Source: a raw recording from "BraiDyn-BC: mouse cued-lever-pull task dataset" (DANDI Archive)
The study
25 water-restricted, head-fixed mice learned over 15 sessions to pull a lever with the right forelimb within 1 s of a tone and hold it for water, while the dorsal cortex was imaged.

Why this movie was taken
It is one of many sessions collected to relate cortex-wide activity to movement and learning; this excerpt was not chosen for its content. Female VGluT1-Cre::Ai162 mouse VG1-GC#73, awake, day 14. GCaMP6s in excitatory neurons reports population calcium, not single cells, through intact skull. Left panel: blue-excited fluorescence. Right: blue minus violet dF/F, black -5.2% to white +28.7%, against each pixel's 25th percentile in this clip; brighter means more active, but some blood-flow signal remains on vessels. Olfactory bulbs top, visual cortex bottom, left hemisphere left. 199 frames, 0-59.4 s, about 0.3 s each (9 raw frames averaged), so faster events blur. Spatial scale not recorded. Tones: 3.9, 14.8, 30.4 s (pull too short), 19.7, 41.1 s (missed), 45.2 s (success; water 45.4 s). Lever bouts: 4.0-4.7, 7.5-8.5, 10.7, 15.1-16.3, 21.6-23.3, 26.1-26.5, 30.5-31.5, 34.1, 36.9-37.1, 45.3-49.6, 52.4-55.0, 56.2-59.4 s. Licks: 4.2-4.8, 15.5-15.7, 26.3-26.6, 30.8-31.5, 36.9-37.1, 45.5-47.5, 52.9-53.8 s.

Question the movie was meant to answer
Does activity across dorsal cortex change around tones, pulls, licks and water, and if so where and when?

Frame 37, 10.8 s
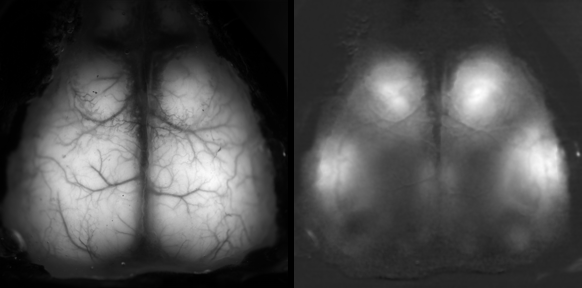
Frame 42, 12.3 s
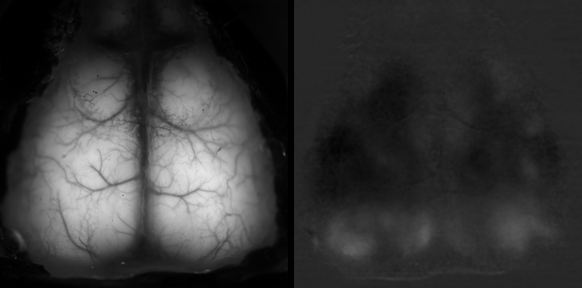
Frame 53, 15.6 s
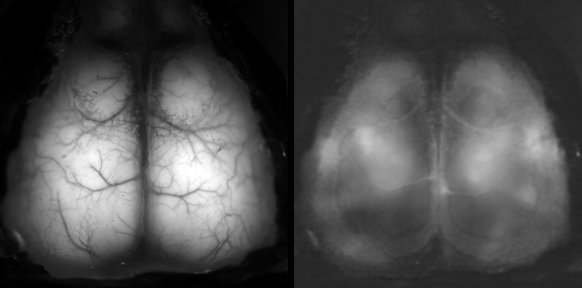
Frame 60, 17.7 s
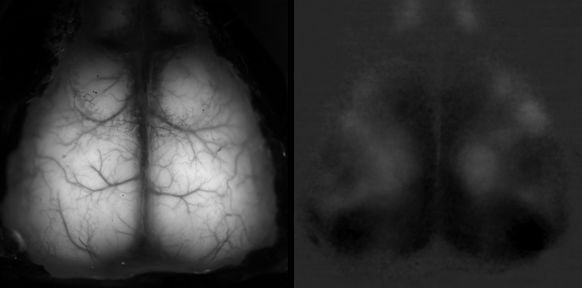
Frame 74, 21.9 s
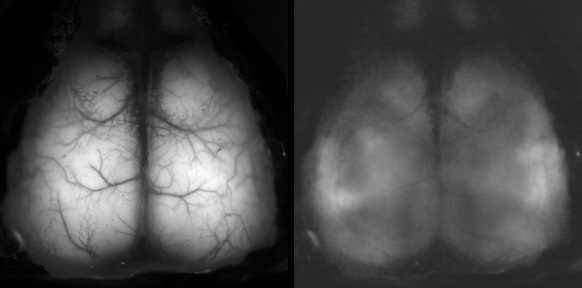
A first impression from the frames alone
Two separate lateral territories, both called whisker cortex in the notes, engage in opposite states. Seen: the lateral pair that peaks with medial frontal cortex at 10.8 s lies clearly anterior to the posterolateral pair that peaks with limb cortex at 23.7, 57.6 and 59.1 s. During the hold and between bouts (49.2, 50.7, 55.8 s) the anterior lateral territory is a dark island, bounded by a forelimb arm in front and a posterolateral band behind. At 21.9 s both territories are active, as if one state were passing into the other. Inference: these may be different body maps, for example barrel field versus lateral/caudal whisker, trunk-border or posterior parietal cortex. 'Whisking' would then not explain both states. The sparing of the anterior island suggests that body effort excludes or suppresses part of face/whisker cortex.

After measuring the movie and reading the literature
Two side-of-brain touch areas follow different movement networks
In three of four mice pulling a lever, two patches in the side of the cortex usually brightened together, but the front one leaned towards frontal motor cortex and the rear one towards limb cortex; they did not switch each other off, and which body parts they serve was not tested.

What could not be tested comes first: no atlas border, touch map or whisker trace was available, so the names of the patches and the cause of their activity are inference.

The reader saw bright lateral patches in different places at different times. That is right. At 10.8 s a pair lies at y = 164-169 px with medial frontal cortex; at 22.5-23.7 and 57.6-59.1 s a pair lies at y = 192-202 with limb cortex. Blue fluorescence alone gives nearly the same places. The rear patch is not spread from limb cortex: a dip separates them in 10 of 10 frames on each side.

Their partners differ. The front area follows the frontal trace and the rear area the limb trace in both halves of the clip. With positions carried over by limb landmarks only, this graded bias holds in 4 of 5 other movies, so in 5 of 6 movies and 3 of 4 mice; rec_16130949 fails, partly through poor registration. Peak by peak the relation is strong in the main movie (r = 0.81) but ranges from 0.11 to 0.78 elsewhere.

The stronger wording fails. The areas correlate positively in 6 of 6 movies, and at 12 of 16 activity peaks here both exceed 4%. The front area rises with body load (0.73) and stays above its 25th-percentile baseline in limb-active frames. Its difference from the rear area falls with load (-0.67), which shows relative lag, not suppression. The dark island has a clear rim at 49.2 and 55.8 s, a weak one at 50.7 s on one side and none at 57.6 s. Nor is the front territory one fixed spot: its peak moves between y = 135 and 174, and at 53 s, with licking, it leads although limb exceeds frontal cortex. Clear rear dominance occurs at only 3 of 16 peaks, plus the last bout.

Averaging nine frames could hide brief opposition but would not create two positions; the short excerpt cannot say how common each pattern is.

The front area is probably barrel and perhaps nose or mouth cortex; the rear one may be trunk, area A or rostrolateral cortex. Area A carries posture, but anterior RL also answers whiskers, and a moving zone within one face map remains a real rival. The source passages found do not report the split. The nearest paper opened, PMC11136495, already reports movement correlations stronger in limb than in barrel, nose and mouth cortex in an example session. What is left is a modest wide-field illustration. The authors' atlas masks and face camera would settle identity.

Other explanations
1. One barrel or face map whose active zone moves with the movement made (rostral nose/mouth, mid-barrel, caudal barrel). About 35%. For: the anterior maximum is itself not fixed (y 135-174). Against: the posterior maximum is stable (y 192-202), continues as a band to limb cortex and lacks frontal weight. Needs touch mapping.
2. Light spread from limb cortex makes the posterior patch. Under 5% in the main movie. Against: dip in 10 of 10 frames per side; the anterior area is, by my coordinates, no further from limb cortex (54 against 60 px), so spread would not favour the posterior one. For: the dip is seen in only 3-9 of 10 frames per side in other movies. Spread could contribute to the frontal-anterior link, because the anterior area is nearer frontal cortex.
3. Blood flow, violet subtraction or display. About 5% for the two peaks. Against: blue-only agrees, other mice. For: the violet channel was unavailable, and blue alone still contains blood signal. Late midline flash excluded by dropping the last 3 frames.
4. True suppression of the anterior area by body effort. About 7%. For: anterior minus posterior falls with load (r = -0.67) and has negative limb weight. Against: the anterior signal itself rises with load (0.73) and with limb cortex (0.75-0.76). Relative inhibition hidden by GCaMP and 0.3 s averaging remains possible.
5. Different behaviours: brief face/whisker acts against sustained effort or posture. Compatible with the best explanation, untested. Against a simple frontal rule: at 4.8 and 53.1 s, both with licking, the anterior area leads although limb exceeds frontal cortex.

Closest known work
Nearest: PMC11136495 (opened in passages), two-photon mesoscope during walking and whisking. Same: in an example session, neurons with high movement/arousal correlation concentrate in M1, limb and dorsal auditory cortex, lower (not absent) in barrel, nose and mouth; one walk/whisk group concentrates in MOs, SSn, VISrl and VISa. Differs: single cells, no paired lateral patches, no lever task. It also warns against a simple parietal reading: in one session left VISrl had no significant mean correlation with walking or whisking.
PMC13537763 (opened in passages): area A, between trunk S1 and AM, represents posture. No comparison with barrel cortex in the passages read.
PMC12436497 (opened in passages): whisker touch drives S1, S2 and RLa behind S1. Evoked, not movement.
PMC10120783 (opened in passages): locomotion; lateral parietal nodes taken as barrel cortex change connectivity at walk start. Does not split them as here in the passages read.
PMC9201596: not in the open collection. Other hits seen only as titles and openings.
Left as new: only the wide-field illustration of the paired, bilateral, graded split in this task.

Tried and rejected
Opposite states: rejected, positive correlation in 6 of 6 movies. Limb spread: rejected in the main movie. Subtraction artefact: blue-only agrees. 'Universal in all mice': rejected, rec_16130949 fails. 'Two fixed spots': rejected for the anterior one, whose peak moves. 'Island at every named frame': rejected, clear at two of the three hold/between-bout frames. NMF gave separate posterolateral and frontal plus anterior-lateral components in the main movie and day 13; descriptive only, less clear elsewhere. Not possible: atlas borders, whisker motion, violet channel, rest of session. Could processing cause it? The 9-frame averaging can merge fast sequential events into apparent co-activity, so it could hide brief opposition but not make two positions. The per-pixel 25th percentile baseline could shift levels between patches, not the position of a 20-28% peak. The 59 s excerpt holds few posterior-dominant episodes and cannot give their frequency.

